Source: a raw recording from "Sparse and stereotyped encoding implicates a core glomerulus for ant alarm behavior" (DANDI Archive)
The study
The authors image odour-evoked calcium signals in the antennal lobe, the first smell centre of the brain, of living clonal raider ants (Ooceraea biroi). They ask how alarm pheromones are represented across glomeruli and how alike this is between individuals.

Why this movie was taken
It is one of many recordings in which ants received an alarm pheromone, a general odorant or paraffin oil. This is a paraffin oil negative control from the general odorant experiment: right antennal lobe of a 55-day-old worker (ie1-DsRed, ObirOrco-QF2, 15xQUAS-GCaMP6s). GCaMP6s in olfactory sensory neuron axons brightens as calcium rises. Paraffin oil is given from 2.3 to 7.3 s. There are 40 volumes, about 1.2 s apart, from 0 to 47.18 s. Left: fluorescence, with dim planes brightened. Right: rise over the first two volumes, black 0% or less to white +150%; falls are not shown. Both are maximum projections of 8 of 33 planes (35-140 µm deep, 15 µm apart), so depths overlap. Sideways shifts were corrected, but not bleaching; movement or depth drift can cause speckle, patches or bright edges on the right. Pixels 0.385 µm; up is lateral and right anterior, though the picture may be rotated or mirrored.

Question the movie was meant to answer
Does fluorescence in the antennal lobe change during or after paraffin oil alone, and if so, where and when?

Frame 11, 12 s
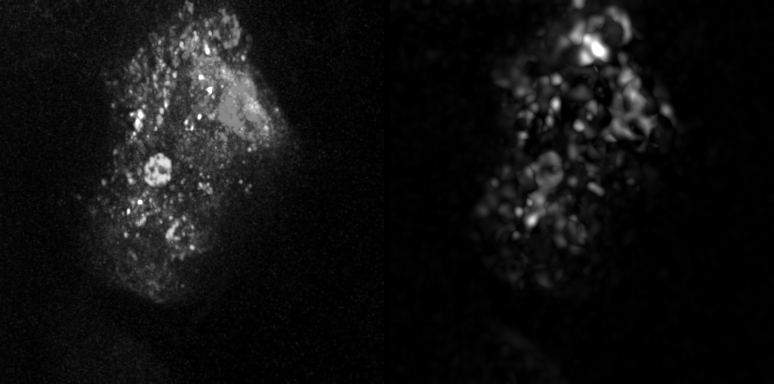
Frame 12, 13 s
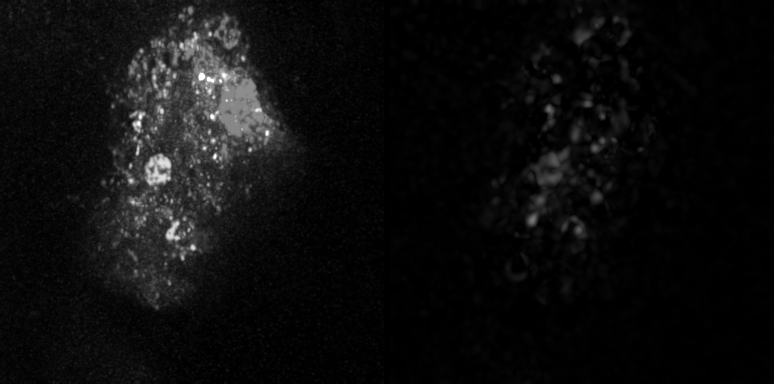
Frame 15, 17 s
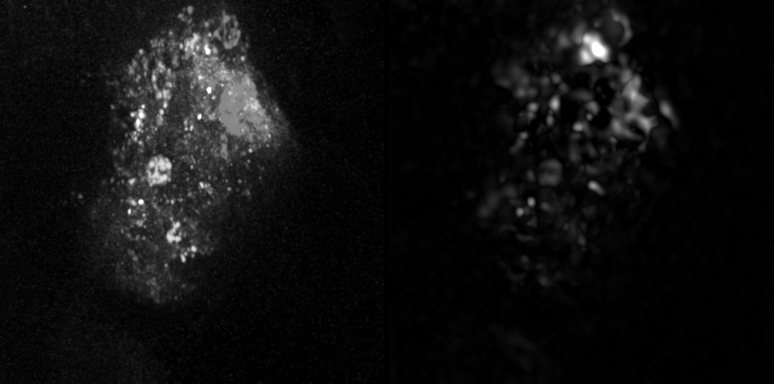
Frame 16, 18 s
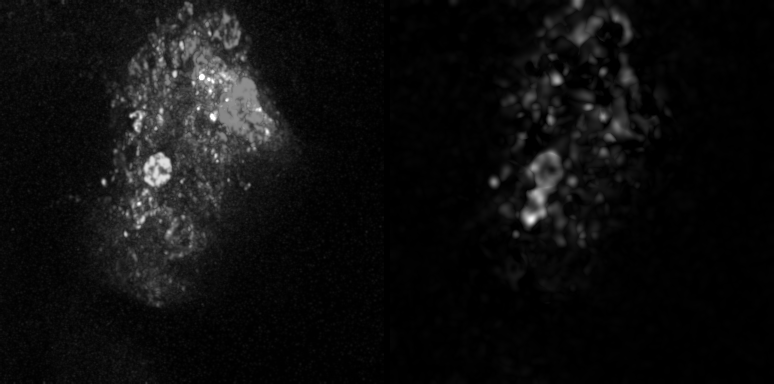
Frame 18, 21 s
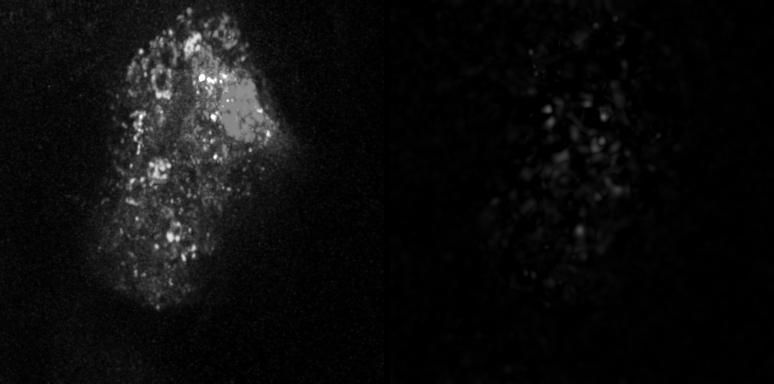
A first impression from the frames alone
Lobe shifts have a fixed order: the narrow end leads, the rounded glomerulus and chain lag. Seen: at 17 s the narrow-end cluster reaches the map's ceiling while the chain stays low; at 18 s the cluster has collapsed and the chain and disc rim are strongest. The same order recurs: cluster or dense-region edges without the chain at 38 and 42 s, then the chain at 39 and 44-45 s. The disc or chain also lingers after the cluster has gone, at 13, 19, 28 and 46 s. Established: planes of one volume are scanned at different times, so a brief movement can hit late planes of one volume and early planes of the next. Inference: the notes' different 'kinds' of excursion, and apparent two-step returns, may be one stereotyped, brief displacement sampled at different phases. If scan order does not explain the lag, the lobe may deform progressively from the narrow end, or the two regions may be active in sequence.

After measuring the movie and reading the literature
Ant brain jerks, seen slice by slice
In one ant given only odourless oil, parts of the smell centre tend to brighten one after another, but this is most likely a brief movement of the brain caught at different moments because the microscope scans one depth after another, which could not be tested directly here.

The test that would settle this, plane-by-plane displacement with acquisition times, could not be run: the movie is an 8-plane maximum projection. That projection overlays planes scanned at different times, and with per-plane shifting it could itself produce an apparent order.

This is a paraffin-oil control, yet the lobe shows ten brief excursions in 47 s. The cluster begins first in 6 of 10, begins together with the chain in 4 of 10, and never begins second. At 17 s the cluster stands at 70% and the chain at 12%; one volume later at 18% and 56%. The order is significant when frames are permuted (p = 0.0004) but weaker when each event counts once: chain delay 0.21 volume, p = 0.067; disc delay 0.29 volume, 9 of 10 events, p = 0.029; one event runs the other way. It is a tendency rather than a fixed law.

It is not an order of place. A ring in the narrow-end half lags with the disc and the wide-end structures, while texture at the chain's location already changes in cluster-only volumes. Position explains 6-12% of the lag here, and 18% at most in the other ant with a lag structure, whose map is partly zoned.

It does not look mainly like calcium. Glomerular sections are exchanged for other sections and return within three volumes. In large excursions 12-21% of pixels rise while 9-15% fall, with summed intensity within 3% of neighbouring quiet frames. Against this, a small net rise is usual and small excursions contain more rises than falls, so a minor calcium part is not ruled out.

A brief movement sampled slice by slice fits best. At 27.5 planes per second a volume lasts 1.2 s, so a movement can begin after one structure is scanned and before another. If both follow one waveform, similarity should fall with the sampling interval; it does: 0.62, 0.37, about zero, -0.27. The chain is better predicted from present and previous cluster values than from present and next (leave-one-out R2 0.49 against 0.30).

Seen are the tendency, the exchange of anatomy and the interleaving. Untested are scan order as the cause, the movement's direction and its source. A real delay between depths would look the same. Lag order appears in 1 of 5 other movies, another ant's control, and not in this ant's two odour movies.

The source paper could not be opened; the record is silent. The nearest opened paper, from the same laboratory, excludes trials for motion artefacts. What is left is a caution against reading sequences from volume-to-volume changes.

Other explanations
(a) Real delay between parts of the tissue, i.e. progressive deformation (about 10%). For: mathematically the same as a scan offset for two ROIs; in rec_16004574 the lag is partly zoned by position (mean lag index by fifths +0.18, +0.09, -0.16, -0.16, 0.00; quadratic R2 0.18). Against the narrow-end version: a narrow-half ring lags; position explains little in the main movie (linear 0.06-0.07, quadratic 0.12). Zoning could also arise if depth varies with position. Not excluded between depths.
(b) Sequential neural activity (about 3%). For: GCaMP; small net rises. Against: replaced anatomy, accompanying falls, return within 1-3 volumes, events spread from 2 to 45 s rather than tied to 2.3-7.3 s. The same ant's ethanol movie shows a slowly decaying change instead, though it moves too.
(c) One displacement with different nonlinear tuning per structure and no time offset (about 6%). For: left-panel cluster brightness is lowest at f16 (85.1), and the event-level delay is only borderline for the chain (p = 0.067). Against: no reason for a consistent sign in time.
(d) Rendering (per-plane shift, maximum over planes) alone, about 1%; it can add to the pattern and cannot be separated here.

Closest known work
Nearest opened: PMC11265976 (passages). Same ant line, scanning and paraffin control; reports motion artefacts visible in max projections as grounds for excluding trials. Left over: only the order of changes across structures within an artefact, in one movie; no new biology.
PMC7318612 (opened, passages): axial shifts of microns alter intensity of small structures in mouse two-photon imaging. Same artefact class; differs in single plane, mouse cortex, no order across planes.
PMC13733831 (abstract only): spontaneous calcium events in O. biroi pupal sensory neurons, synchronous and rhythmic near eclosion. Differs: pupae, synchronous across the population.
PMC10334690: source paper, could not be opened.
Slice-to-volume MRI papers from search 29: not opened; the general problem of motion during sequential slices.

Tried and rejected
Array loading failed first (2-D grey files) and was redone. Smooth narrow-to-wide gradient in the main movie: rejected, R2 0.06-0.12. Whole-ROI texture lag for disc, chain and C: not significant, chain with reversed sign; ring (lagging, p 0.005) and dense edge (leading, p 0.007) were, 2 of 5 tests uncorrected; both survive correction for five. Frame permutation treats frames as independent, so an event-level sign-flip test was added and is weaker (chain p 0.067, disc p 0.029). An earlier statement that mean brightness hardly changes rested on five chosen frames: f3, 8 and 11 show +2.8 to +4.6% against the pooled baseline, and most show small net rises against local baselines. Top-hat simulation is only qualitative. Plane depth per ROI could not be recovered.

